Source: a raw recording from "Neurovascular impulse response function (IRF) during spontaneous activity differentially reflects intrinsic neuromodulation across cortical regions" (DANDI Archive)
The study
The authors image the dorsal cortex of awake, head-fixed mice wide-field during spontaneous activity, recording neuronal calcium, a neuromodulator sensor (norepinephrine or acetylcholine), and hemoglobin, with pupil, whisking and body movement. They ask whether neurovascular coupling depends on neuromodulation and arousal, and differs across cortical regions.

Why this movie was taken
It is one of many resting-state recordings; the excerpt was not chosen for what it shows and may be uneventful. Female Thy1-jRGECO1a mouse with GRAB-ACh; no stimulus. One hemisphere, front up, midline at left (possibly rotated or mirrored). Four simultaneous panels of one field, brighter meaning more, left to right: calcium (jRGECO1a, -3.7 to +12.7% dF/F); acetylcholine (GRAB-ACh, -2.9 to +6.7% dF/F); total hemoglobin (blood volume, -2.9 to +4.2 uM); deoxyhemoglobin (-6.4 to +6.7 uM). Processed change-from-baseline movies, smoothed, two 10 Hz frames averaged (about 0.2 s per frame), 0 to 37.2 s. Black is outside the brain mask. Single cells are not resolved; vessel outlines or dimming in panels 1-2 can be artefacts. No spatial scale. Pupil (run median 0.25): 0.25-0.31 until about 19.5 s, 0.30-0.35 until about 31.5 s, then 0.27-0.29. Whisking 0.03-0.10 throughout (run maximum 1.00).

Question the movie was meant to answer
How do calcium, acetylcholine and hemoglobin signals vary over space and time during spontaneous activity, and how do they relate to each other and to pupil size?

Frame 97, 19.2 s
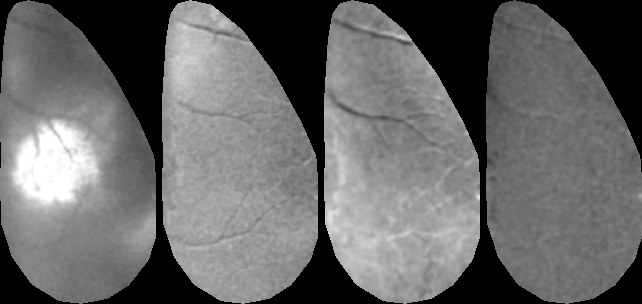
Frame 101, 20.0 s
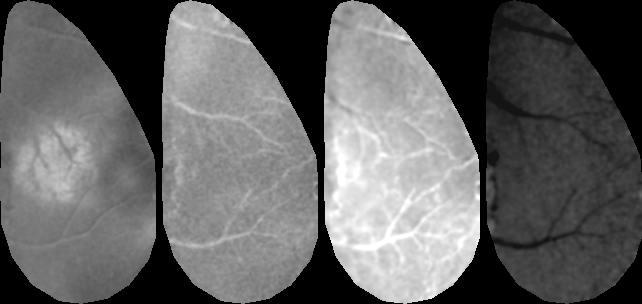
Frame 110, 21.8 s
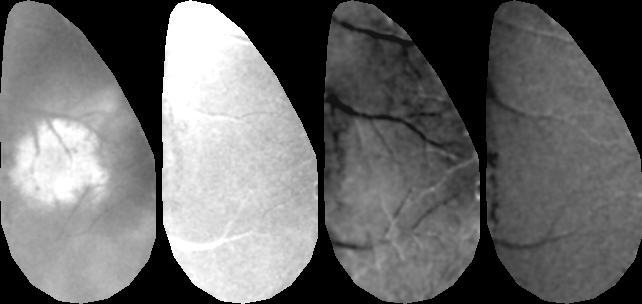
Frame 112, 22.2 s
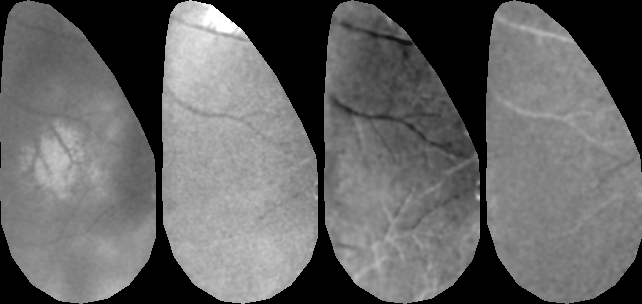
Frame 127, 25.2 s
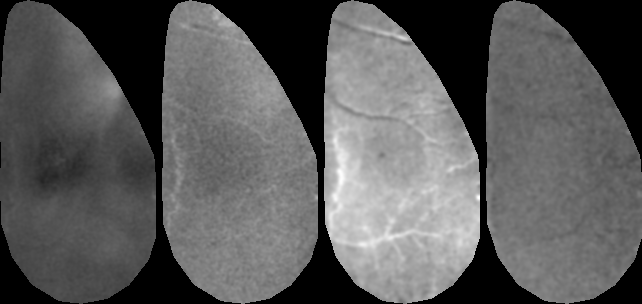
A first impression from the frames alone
A near-maximal medial burst with the largest acetylcholine surge is followed by little blood response and by deoxygenation. Seen: the medial pyramidal population fires at 21.8 s about as strongly and widely as at 19.2 s. The 19.2 s burst was followed by a large volume rise and deep deoxyhemoglobin washout at 20.0 s. After 21.8 s, volume recovers only modestly in medial and posterior cortex and stays low frontally at 22.2, 23.2 and 24.4 s, while deoxyhemoglobin climbs to a global peak at 24.4 s. The later 28.6 s burst, again with a hemisphere-wide acetylcholine surge, gives a brief medial and posterior refill by 29.0 s, then draining and a deoxyhemoglobin peak near 31.2 s. Inference: similar calcium bursts give very different blood responses depending on recent history or neuromodulatory state. Arousal-linked noradrenergic constriction, vessel refractoriness after the previous response, or superposition on a post-response undershoot could each explain it. This bears directly on whether coupling depends on state.

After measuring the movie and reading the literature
One strong cortical burst drew little extra blood
In one mouse, one of four strong bursts in a patch of cortex was followed by little or no extra local blood volume, on top of a swing in blood shared by the whole hemisphere, but a later burst with almost as much acetylcholine was not weakened, so the cause is unknown.

First, what could not be tested: the decisive check, a kernel over the full run with acetylcholine and interval as factors, needs data outside this 37 s excerpt. Norepinephrine, breathing and blood pressure were not recorded here. Everything about the weak burst rests on 1 of 4 bursts in one mouse.

The reader's description holds. Medial calcium peaks equally at 19.2 and 21.8 s, yet total hemoglobin gains 2 uM after the first and only climbs from a trough to about zero after the second; deoxyhemoglobin reaches 2.7 uM at 24.4 s. The 21.8 s burst is shorter, with about 60% of the calcium area, and volume was falling before it.

Much of this is not local. One hemisphere-wide component carries 92-97% of deoxyhemoglobin variance in 6 of 6 movies. The volume fall from 20.0 to 21.4 s was about equal in burst territory, surround and front. Its driver is untested: arousal-linked constriction, breathing or pressure all fit. Some one-frame drops are strongest at the midline, suggesting veins, movement or optics, but the main fall is not. Acetylcholine helps predict frontal volume beyond shifted controls in 3 of 5 movies and worsens deoxyhemoglobin prediction in one; it may only track arousal.

Subtracting surrounding cortex exposes the local response. I first judged it intact, because a fixed calcium kernel follows the held-out trace with r 0.92. A stricter test reversed this. Removing the 21.8 s burst from the input improves the prediction in 5 of 5 surrounds, and its fitted local gain is between -0.91 and 0.44. So this burst did yield little extra local volume.

The general rule fails. The 28.6 s burst, also about a second after a predecessor and with acetylcholine at 4.9% against 5.3%, has gain above 1 in 5 of 5 surrounds. That argues against acetylcholine amplitude or simple refractoriness. Mild saturation, history or acetylcholine terms reduce error with some surrounds and not others, so none is established. In the same mouse's other clip the single burst has gain 0.63.

Processing could contribute. The movies are change-from-baseline, smoothed, averaged in pairs and cut to 37 s; this cannot create a seconds-long difference between two bursts, but hemoglobin cross-correction, ACh clipping and the choice of surround can alter amplitudes, and the posterior surround breaks the local model.

The dataset's own record reports coupling failure in high arousal, and frontal hemodynamics falling with arousal is published (PMC11209646). What is left is a single-burst example of variable gain with no identified cause.

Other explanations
(a) Linear kernel with undershoot (reader's refuter): came out mixed. Raw territory HbR in the held-out 21-25 s is predicted (r 0.88, peak 2.0 at 24.6 s vs 2.7 at 24.4 s), raw HbT poorly (r 0.49, error -0.84 uM), local HbT over-predicted. Sole account 0.2.
(b) ACh amplitude lowers local gain: against, the bursts with ACh 5.3 and 4.9% have low and high local gain and opposite raw HbT errors (-0.84, +1.11). For: dividing calcium by an ACh term lowers late-burst error in the default and ring surrounds (0.24 to 0.19-0.20; 0.19 to 0.16), but not consistently in the other three. 0.1.
(c) Refractoriness or saturation: mixed. For: cap at 2% gives 0.18 and mild history 0.20 vs linear 0.24 (default); the other clip's single burst has gain 0.63 and plateaus. Against: 28.6 s, also about 1 s after a burst, has gain above 1, and caps/history worsen the whole-outside surround. 0.3.
(d) Arousal/NE constriction for the frontal/global part: NE not measured. Pupil rises after 19.5 s. Frontal ACh test, five movies: HbT beats shifted ACh at p 0.02 (floor, uncorrected) in 3 of 5, p 0.06 in 2; HbR in 3 of 5, p 0.10 and 1.00 in the others, where ACh worsened R2 from -1.08 to -2.19 in rec_16124002. 0.45 as contributor.
(e) Systemic oxygenation, breathing or venous pressure: HbR uniformity; three one-frame HbT drops are midline-weighted (-1.9, -2.6, -2.3 vs inner -1.0, -1.2, -1.4 uM) and not an edge effect, as the lateral edge is not raised. Against: the main 20.0-21.4 s fall is not midline-weighted (-2.7 vs -2.9), nor is the 28.2 s step, and fast drops in other movies are midline-weighted only in some. No breathing trace. 0.5 as contributor.
(f) Motion: no excess vessel shift at these frames, but the test is weak.

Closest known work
Nearest: the dataset record (opened): same data, IRF failure in high arousal repaired by NE. Left as new: a single burst with low local gain next to a similar burst with normal gain.
Nearest paper opened: PMC11209646 (passages read): frontal hemodynamics fall with arousal while voltage rises, NE constriction suggested; no ACh sensor, no bursts.
PMC6893036 (passages): breathing shifts oxygenation globally without local dilation; locomotion.
PMC11785022 (passages): stimulus undershoot at 2-4 s needs type-I nNOS neurons; evoked.
PMC12017770 (passages): intense pyramidal firing constricts arterioles; optogenetic.
PMC11177117 (passages): very similar imaging; 3-9% jRGECO1a crosstalk into green, hemoglobin correction.
PMC5604087 (abstract only): epileptiform events in GCaMP6 lines; a lead on the burst itself, untested.

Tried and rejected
My first report claimed the local response at 21.8 s was largely intact (r 0.92). Deleting the burst refuted that: fit error fell in 5 of 5 surrounds. Against a shifted-calcium null the with-burst prediction reaches p 0.02 for one surround, 0.06 for two, 0.57 and 0.98 for the others. Raw kernel from 0-19 s overshoots (R2 -1.10); caps do not repair raw HbT (best -0.25). The quiet kernel over-predicts local HbT by 0.40 uM in 21.4-24.6 s. In this movie's territory and posterior cortex ACh does not beat its shifted null (p 0.10-0.29). ACh peak against following HbR peak is inconsistent (r 0.28, 0.11, -0.83, 0.59, -0.08). Small bursts vary too: 0.57 and 0.70 uM at 1.4 and 10.0 s, 0.0 and 0.17 at 14.6 and 16.2 s. Not run: full 12,000-frame fit and NE-sensor mice (data not supplied), so the reader's proposed decisive test remains undone.

